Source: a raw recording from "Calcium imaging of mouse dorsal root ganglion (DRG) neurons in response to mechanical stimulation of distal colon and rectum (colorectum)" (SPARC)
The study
The authors image whole DRGs, ex vivo and still connected to the distal colon and rectum, to characterise how colorectal sensory neurons respond to mechanical and chemical stimuli and where they lie in thoracolumbar and lumbosacral ganglia.

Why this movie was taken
It is one of many recordings across mice, ganglia and stimuli, not chosen for its content. It shows the L1 DRG of a male mouse (13.5 weeks, saline group). Stimulus, read from the file name: fluid flow along the colorectal lining (mucosal shear). VGLUT2 sensory neurons express GCaMP6f (brighter when calcium rises); widefield. Only a small share of the neurons serve the colon. Top: fluorescence, reduced in size. Bottom: same field, aligned, each spot's rise over its baseline relative to its surroundings (black none, white 4%), lightly smoothed in space and time. It hides changes shared by the whole field; focus shifts, movement or drifting debris can light it up; rings or crescents when tissue shifts are probably dust. One frame in 9 of 1615 kept (180), so brief events can be missed. No time stamps (complete recordings last about 30-35 s); stimulus onset and scale not recorded.

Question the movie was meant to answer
Do any neurons in this ganglion change their calcium signal during mucosal shear, and if so which, when and for how long?

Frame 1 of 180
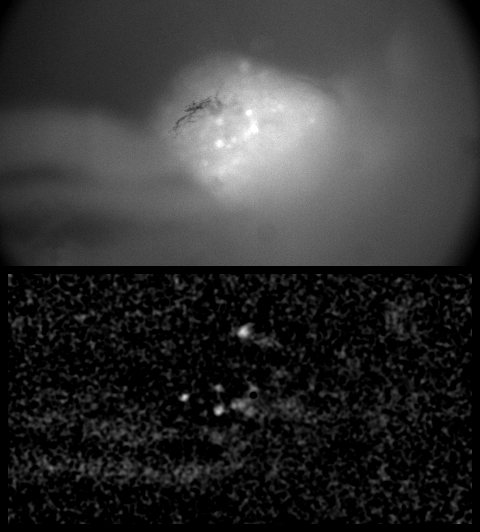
The L1 dorsal root ganglion holds the cell bodies of sensory neurons, packed among satellite glia. Each neuron sends one axon branch to the periphery and one to the spinal cord. A small share of them innervate the colorectum. There, flow along the lining can deform their endings and open mechanically gated channels. Spikes that reach the soma let calcium in through voltage-gated channels, and GCaMP6f brightens, then fades over roughly a second as calcium is cleared. The experiment asks which somata receive such input during mucosal shear.

The ganglion bulges from its nerve trunk, and a few bright somata stand out against out-of-focus tissue glow; the dark branching strands are probably pigment cells in the capsule. High resting brightness may mean strong expression or raised calcium, so it does not by itself identify a colonic neuron. Two central somata and a spot at the ganglion's upper edge already sit slightly above baseline, as does a spot near the pigment with no obvious soma. These cells may be spontaneously active or recovering from earlier firing, but bleaching or settling focus could also raise the first frame. The brightest soma in the central cluster appears to sit below its baseline, but its fluorescence is clipped at the recording's ceiling, so neither a dip nor a rise can be read from its core. No shear response can be assigned yet.

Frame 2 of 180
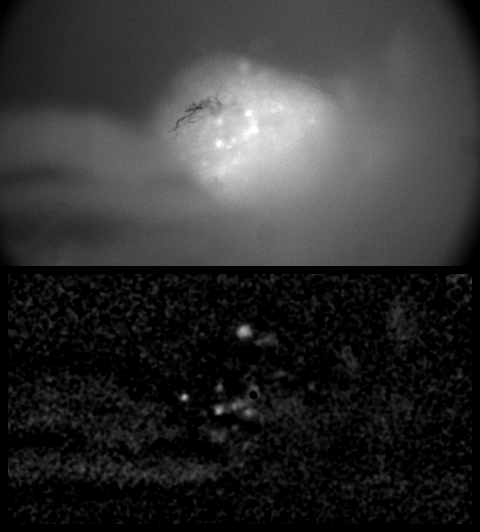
The ganglion shows no clear new calcium response over this interval, probably about 0.2 s if the recording lasts 30–35 s. The raised sites persist in place: the one at the upper edge, the one beside the pigment, and the central somata. None brightens sharply, as a neuron would when a burst of spikes opens its voltage-gated calcium channels. GCaMP6f normally dims only partly in so short a time, and the map is smoothed in time, so this persistence cannot separate sustained firing from slow recovery, bleaching or settling focus.

In the central cluster, a second very bright soma now looks slightly below its baseline, alongside the one already noted. Both are clipped at the recording's ceiling, so while the tissue around them is brighter than usual they look falsely low. They therefore say nothing about whether these two neurons are active or quiet, and a calcium rise in their cores would go unseen. A faint patch just below the raised central soma is sharper but barely above background. No neuron can yet be tied to shear.

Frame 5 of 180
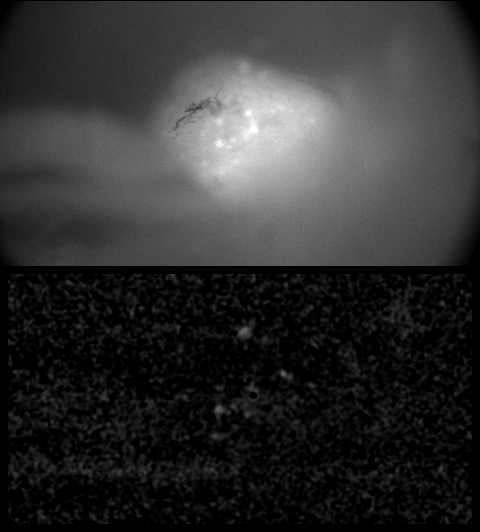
Most raised sites fall back toward baseline together over roughly 0.6 s, with no strong new burst of calcium entry among them. The central somata dim gradually, the upper-edge site stays the most visible, and the ganglion and its nerve trunk both lose about 2% of their fluorescence. Such a shared drift fits bleaching or settling focus at the start better than several neurons ending their firing at once.

The spot beside the pigment stands apart. It drops fastest, from about 4% above its surroundings in the first frame to about 1%, halving in roughly 0.3 s. That is quick for bleaching and is the pace at which GCaMP6f can dim once spiking stops, so this cell may have been firing as the recording began and is now clearing its calcium.

One site moves the other way: a small spot on the far side of the central cluster from the pigment, over one of a pair of modestly bright somata, becomes distinct in this frame. It could be the start of a small calcium rise in one neuron, but it is weak and brand new, and a slight shift could also cause it. Whether it grows and then decays in place will decide.

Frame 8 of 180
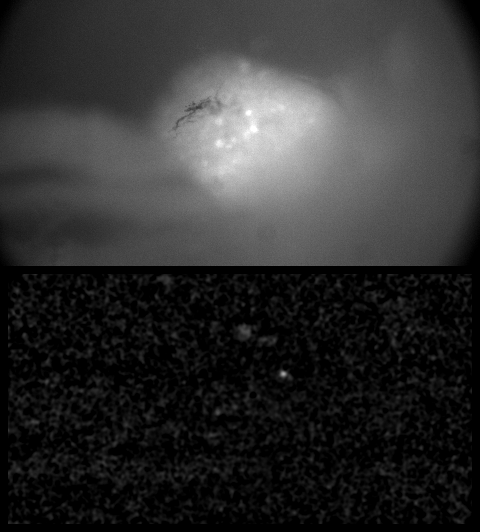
One neuron now probably shows a real calcium rise. The small site beyond the central cluster, first seen in the last note, strengthens step by step over roughly 0.6 s while staying compact and in place, over one of the two modestly bright somata there. Its neighbours are flat or fading, so tissue shift or settling focus explains it less well. A single spike would lift GCaMP6f within about a tenth of a second, so this climb may reflect several spikes adding calcium faster than pumps clear it, although smoothing in time also stretches a rise. The change is only a few percent, perhaps diluted by out-of-focus glow.

The central somata and the nerve trunk continue back toward baseline, supporting a shared early drift. The upper-edge site persists as a broad, weak patch, with a fainter one beside it that is too weak to call. Without a known flow onset, this neuron's activity could be shear-evoked or spontaneous; its decay still has to be seen.

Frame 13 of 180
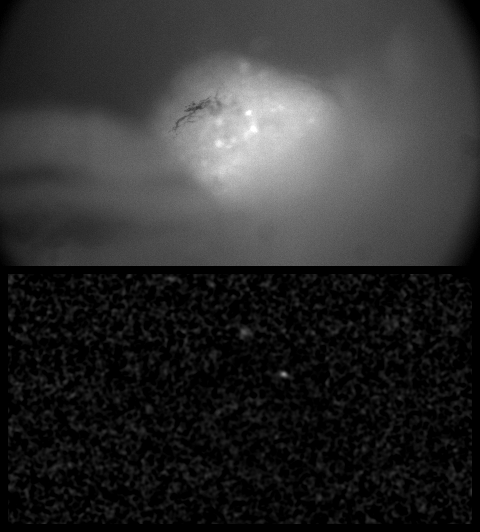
The one candidate neuron, beyond the central cluster, stays raised for about a further second and has dimmed only slightly since the last note. After a brief burst, GCaMP6f would usually lose much of its signal in this time, so the cell probably keeps firing at a low rate, with calcium entry nearly balancing removal by pumps and mitochondria. Slow clearance from a large soma could also hold the signal up, and smoothing prolongs it a little. The plateau leaves room for a less interesting cause, because a small lasting shift of a bright soma would also give a steady offset; a clear decay in place would favour calcium.

The upper-edge site fades slowly and its faint neighbour has gone, while the central somata and nerve trunk merge into the background, as expected if the early drift is ending. No other neuron joins in, so there is no sign of a shared volley from the colorectum, and this cell's link to shear remains open.

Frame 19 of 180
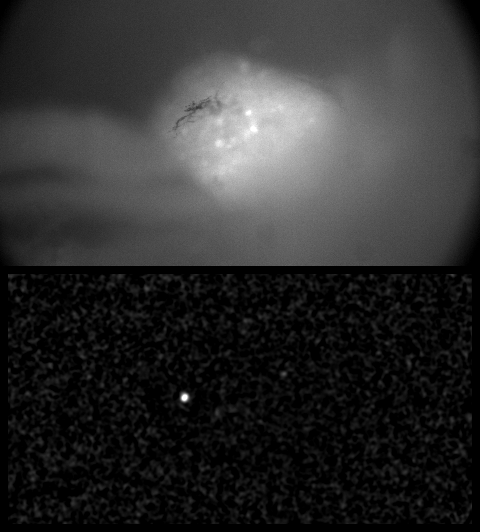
A second neuron now fires, and far more strongly. Within about 0.4–0.6 s, a compact, round spot climbs from background past the top of the map's scale, at the trunk-side edge of the ganglion beside the lower end of the pigment strands; in the fluorescence itself the soma brightens by about 8%. Such a steep rise suggests a burst of spikes opening voltage-gated calcium channels in one soma. No bright soma is obvious there, so it is probably a dim or slightly deep cell, again showing that resting brightness does not predict activity. Movement of the pigment edge would more likely give paired crescents, although a faint arc by a bright central soma hints at slight tissue shift.

Meanwhile the first candidate neuron stays raised until about 0.7 s before the end, then falls in place to about half of its peak or less, as expected if its calcium is being cleared, which strengthens the case for a real transient. The upper-edge site has nearly gone. The two cells' strong phases follow one another with a short overlap; shear could recruit endings at different times, but without a flow onset, spontaneous firing remains possible.

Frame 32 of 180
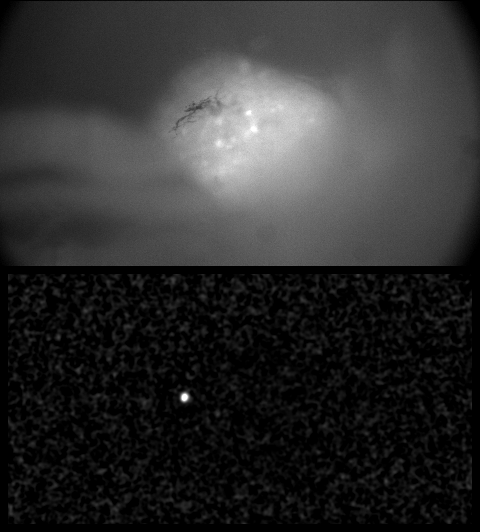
The neuron beside the pigment strands keeps firing, and its sustained calcium response is built from at least three bursts. The map is clipped at 4%, but the fluorescence itself is not: the soma peaks about 10% above its surroundings roughly 0.5 s into this interval, falls to about 4% some 0.5 s later, jumps back to 8% within 0.2 s, sags to about 5.5%, and climbs again to 7–9%. Each sharp return needs renewed spiking that lets calcium in before pumps and mitochondria have cleared the earlier load. Single spikes cannot be counted at this sampling. The spot stays round and fixed, with no paired crescents, which argues against movement of the pigment edge.

The first candidate neuron has returned to background, completing its decay, and no other soma joins in. Prolonged, grouped firing in one cell could fit a slowly adapting ending under continuing or uneven flow, but an ongoing spontaneous discharge would look the same without a known stimulus onset.

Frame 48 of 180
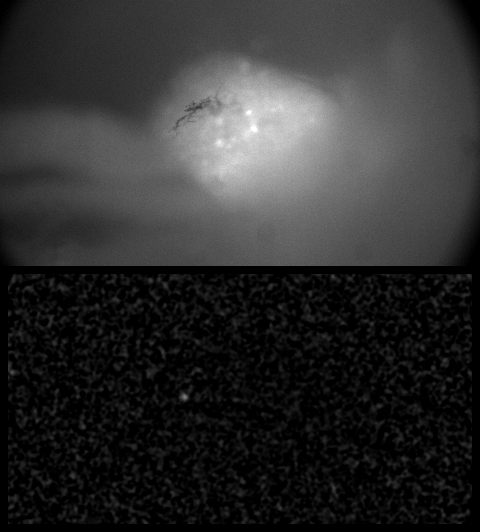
The neuron beside the pigment strands shifts from sustained to intermittent firing. Its calcium peaks once more near the start, at about 9% above its surroundings, then falls to about 1% over the next 1.5 s. It jumps again to about 6% within a single sampled step, under 0.2 s, and by the end has fallen to less than half of that. Both falls halve in about 0.4–0.5 s, the pace expected of GCaMP6f once spiking stops, so pumps and mitochondria are probably clearing calcium with little new entry. The second rise therefore needs a fresh burst of spikes. It confirms the renewed spiking inferred from the earlier dips, now after a much deeper pause.

The second burst is smaller and briefer than the earlier plateau, which reached 9–10%, suggesting fewer spikes. A mechanosensitive ending adapting to continuing flow could weaken this way, but so could irregular spontaneous bursting. No other soma joins in, so this remains one cell's activity, not a shared ganglion response.

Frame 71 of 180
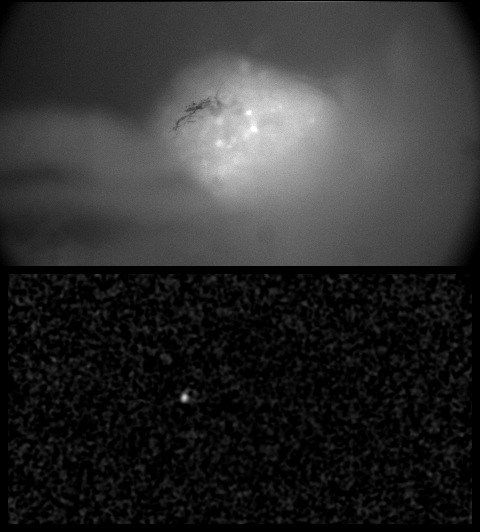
The neuron beside the pigment strands falls silent, then fires again. Its residual calcium clears within about 0.8 s and the soma stays at background for roughly 3 s, long enough for pumps and mitochondria to remove the earlier load. In the last 0.4 s it climbs in the same place, mostly within a single sampled step, to about 4.5% above its surroundings, half the height of its early plateau. A new burst of spikes, rather than leftover calcium, is needed.

A faint ring with a dark centre sits right beside the soma, and a weak patch appears at the nearby ganglion edge; shifting pigment or dust could cause these. Neither comes near the soma's rise, and the ganglion as a whole barely moves at this moment, so movement explains the spot poorly. A decay over about a second would settle it.

The long pause fits irregular bursting better than steady adaptation to constant flow, although uneven flow could also re-excite an ending. No other soma clearly joins in.

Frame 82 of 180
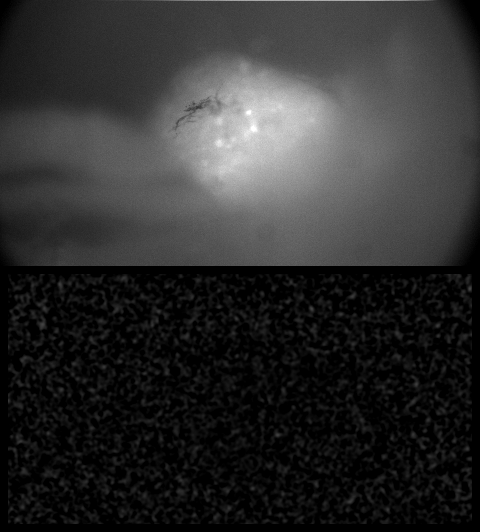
The neuron beside the pigment strands stops firing again, and its calcium probably clears as it did after earlier bursts. The spot dims in place to about half within 0.4 s, leaves only a trace by 0.8 s, and reaches background just over a second after the last note. That is about the pace expected when spiking stops and pumps and mitochondria remove the calcium, so the decay supports a real burst. The ring beside it and the patch at the ganglion edge are lost by 0.4 s. They were weaker and would sink into the noise sooner anyway, so tissue movement may still have added to the peak.

The cell then stays at background for about the last second, and no other soma becomes active. Its discharge has gone from several seconds of sustained firing to brief bursts separated by silence. An adapting ending under changing flow could do this, as could irregular spontaneous bursting.

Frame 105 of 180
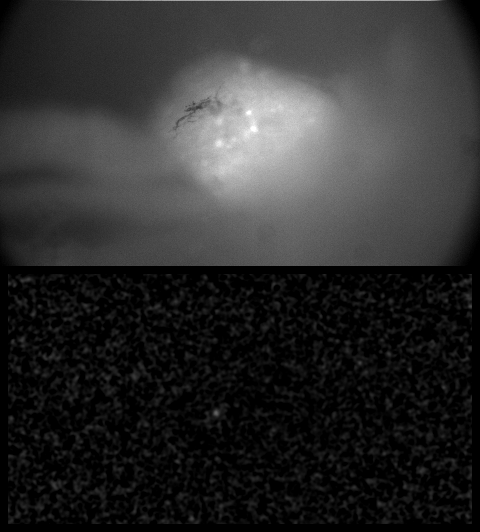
The neuron beside the pigment strands stays silent for roughly 4.5 s, with its soma at background at every sampled moment. A burst as large as its earlier ones would probably have left some calcium behind for about a second, so strong firing has stopped for now, though a few isolated spikes could go unseen. The long pause could mean that the flow has ended or that the ending has adapted, or it could be another gap in irregular spontaneous firing.

A new, weak site appears at a bright soma in the lower part of the central cluster, on the pigment side. It emerges gradually over about the last 3 s, wavering as it grows, and by the end reaches a little over a third of the map's scale. A burst of spikes would lift GCaMP6f within a fraction of a second, so this slow creep looks little like a neuron starting to fire; a gradual rise in low-rate firing is still possible. The signal lies on one edge of the bright soma, and faint arcs appear in the tissue around it, so a slow, small shift of this bright cell fits better. A clear decay in place would favour calcium.

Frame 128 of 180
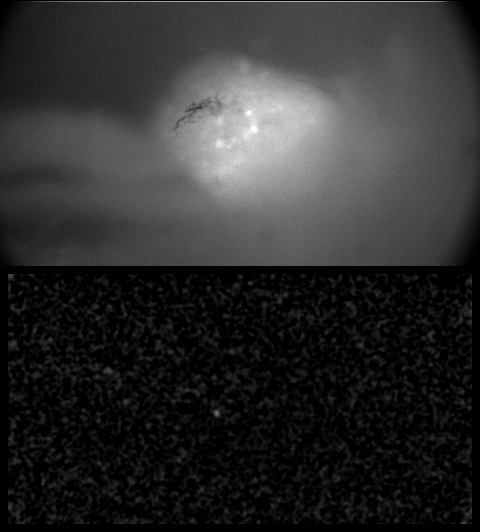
The possible third neuron, at the bright soma in the lower central cluster, keeps a modest signal for about 4.5 s instead of decaying. GCaMP6f would lose most of a single burst's signal within a second or two, so if this is calcium, the cell must keep firing, probably at a low rate, with entry through voltage-gated channels roughly balancing removal by pumps and mitochondria. The signal weakens at about 1.5 s and recovers, but the change is too small to count as separate bursts.

The missing decay leaves the movement explanation open and perhaps makes it stronger. The site still lies slightly to one side of the soma, as a small lasting shift of a bright cell would produce, and a faint arc near the pigment strands again hints at motion. The strongly active neuron beside those strands stays at background, now silent for roughly 9–10 s after its last burst cleared, and no other soma clearly joins in.

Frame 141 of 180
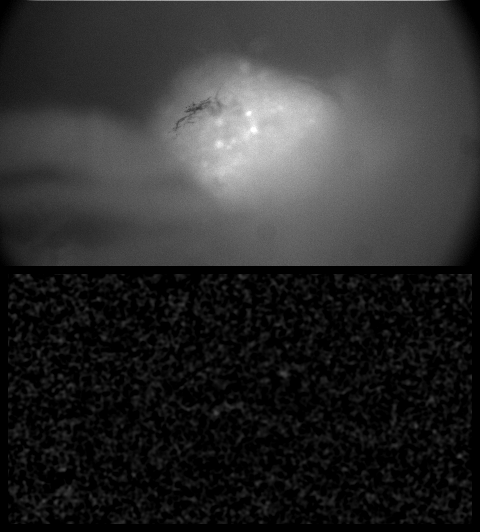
The first candidate neuron, beyond the central cluster, probably begins to fire again. About 0.9 s before the end its soma brightens by roughly 1.5% in a single sampled step, in the same place as its early transient, sinks close to background for about 0.4 s, then returns to almost 2%. This is half to two-thirds of its early height and stands several times above the background flicker, so a few renewed spikes are likely. The tissue also shifts slightly at the end, so persistence and decay in place are needed.

The possible third neuron, in the lower central cluster, still shows no clear calcium transient. Its weak signal has now lasted about 9–10 s, wavering between samples and ending fainter, with curved streaks beside it. Low-rate spiking could keep calcium slightly raised, but the lack of a clean rise and decay, together with those streaks, makes a small shift of this bright soma the more likely cause.

The strongly active neuron beside the pigment strands remains silent, now for roughly 12 s. The ganglion thus shows no coordinated volley, and without a known flow onset its quiet cannot be tied to the flow ending.

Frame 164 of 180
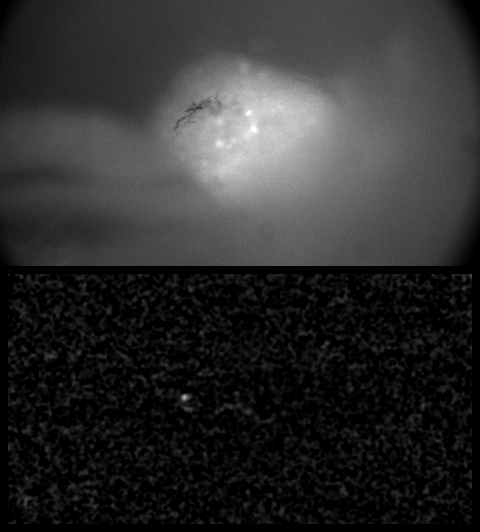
The neuron beside the pigment strands fires again after roughly 15 s of quiet. Its soma goes from background to about 3% above its surroundings within the last 0.4 s, compact and in the same place as its earlier bursts. So long a gap would have cleared all earlier calcium, so this rise needs new entry. A faint arc lay just below it for about 3 s beforehand without such a spot, and is no stronger now, so tissue shift explains the rise poorly; decay in place would confirm calcium. Renewed firing after such a pause fits irregular bursting, or flow that changes or restarts.

The first candidate neuron completes what is probably a second small transient. Its soma stays about 1–2% above its surroundings for some 2.4 s, with more than one peak, then decays to background within about 0.6 s, while the arcs elsewhere persist. The compact spot lies over the same soma as its early response and behaves differently from those arcs, so brief, low-rate firing is the better reading. The possible third neuron has dissolved into curved streaks between the central somata, so movement now explains it best.

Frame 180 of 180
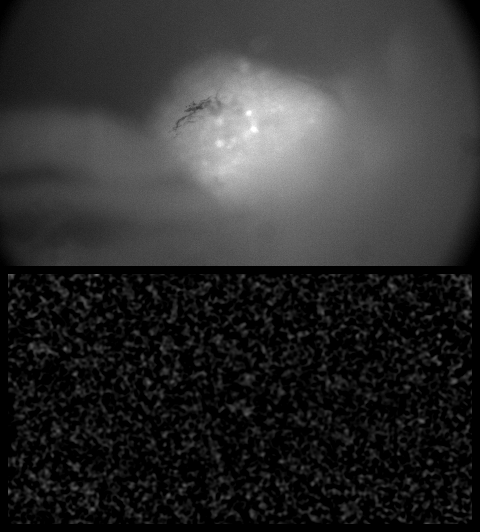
The neuron beside the pigment strands ends its last burst, and its calcium is probably cleared as before. The soma falls in place to a trace within about 0.6 s and to background by about 1 s, then stays quiet. The arc below it outlasts the spot by at least a second, so the two are separate: tissue shift explains the arc, while calcium entry and removal best explain the spot.

A weak spot beside the brightest central soma, already part of the curved streaks there, fades briefly, returns, and stays about 1.5–2% above its surroundings to the end. It shows neither a steep onset nor a decay and is joined to the streak, so movement is likelier than firing, although low-rate firing in a dim neighbouring cell cannot be excluded.

Overall, one neuron clearly responds, with several seconds of bursting calcium followed by brief bursts and long silences, and a second probably shows two small transients, one early and one late. There is no shared volley. Without the flow onset, or proof that these cells serve the colon, shear-evoked and spontaneous firing remain indistinguishable.

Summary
Colorectal afferents whose endings are deformed by flow can fire spikes that reach the DRG soma, where voltage-gated channels admit calcium and GCaMP6f brightens until the calcium is cleared. Times assume 30–35 s in total. Most of the ganglion shows only an early shared fade, probably bleaching or settling focus. One neuron beyond the central cluster shows a probable small transient of about 3% from about 1 to 4 s, and probably a weaker one of about 2% from about 25 to 29 s.

A neuron beside the pigment strands rises strongly at about 3 s and stays high until about 6–7 s in at least three bursts, peaking near 10%. After a deep dip it fires a smaller burst near 8 s. Brief bursts follow near 13 s and 30 s, separated by about 15 s of quiet; each clears in about a second. This neuron's site is already raised in the first frame and fades there as fast as after its later bursts, so it was probably active when recording began. A possible third neuron is better explained by movement.

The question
The movie answers this partly. During the recording, one neuron clearly changes its calcium: the cell beside the pigment strands, strongly by frame 19, sustained through frame 32, intermittent by frame 48, again at frames 71 and 164, with decays by frames 82 and 180. A second, beyond the central cluster, probably shows two weak transients: one visible at frames 8 and 13 and about half gone by 19, the other starting shortly before frame 141 and over by 164. The soma marked at frame 128 is probably movement. No shared volley appears among the sampled frames, but the two brightest somata are clipped and cannot be judged. Flow onset is unknown and colonic projection unproven. Both cells also fire in another recording of this ganglion, probably during distension, and both stay silent in a second shear recording of the same field, while other cells fire there. Their activity therefore cannot be assigned to shear.

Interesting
1. The bursting neuron was probably active when recording began. Its site is about 4% raised in frame 1 and halves in about 0.3 s, like its later bursts and faster than the other clearly raised sites, which would suggest ongoing or spontaneous discharge. Colorectal mucosal afferents are generally silent at rest (PMC6288476), so this would be unusual for that class. Confidence is moderate, since the early drift overlaps. Recording a long, flow-free baseline, then repeating timed flow, would test it.

2. That neuron goes from grouped, sustained firing to brief bursts with unequal pauses, and also fires repeated bursts in the probable distension recording. This could reflect adaptation with later re-excitation by uneven flow or gut contraction, or intrinsic bursting. A cell excited by both stretch and flow would be muscular-mucosal, a class described only in the pelvic pathway (PMC6288476), whereas L1 serves the splanchnic one; this favours firing unrelated to flow, or an unusual cell. I am confident of the bursts, unsure of the cause. Pairing imaging with pressure and flow records, then blocking gut contraction or nerve conduction, would separate these.

3. The most active soma looks dim at rest, so resting brightness does not predict activity. The bright central somata that are not clipped show no convincing transients; they may express more sensor, or simply not serve the colon. The two brightest are clipped throughout and could hide responses. Confidence is moderate, as depth affects brightness. Lower exposure, colonic retrograde tracing, a calcium-independent reference marker and direct nerve stimulation would test this.

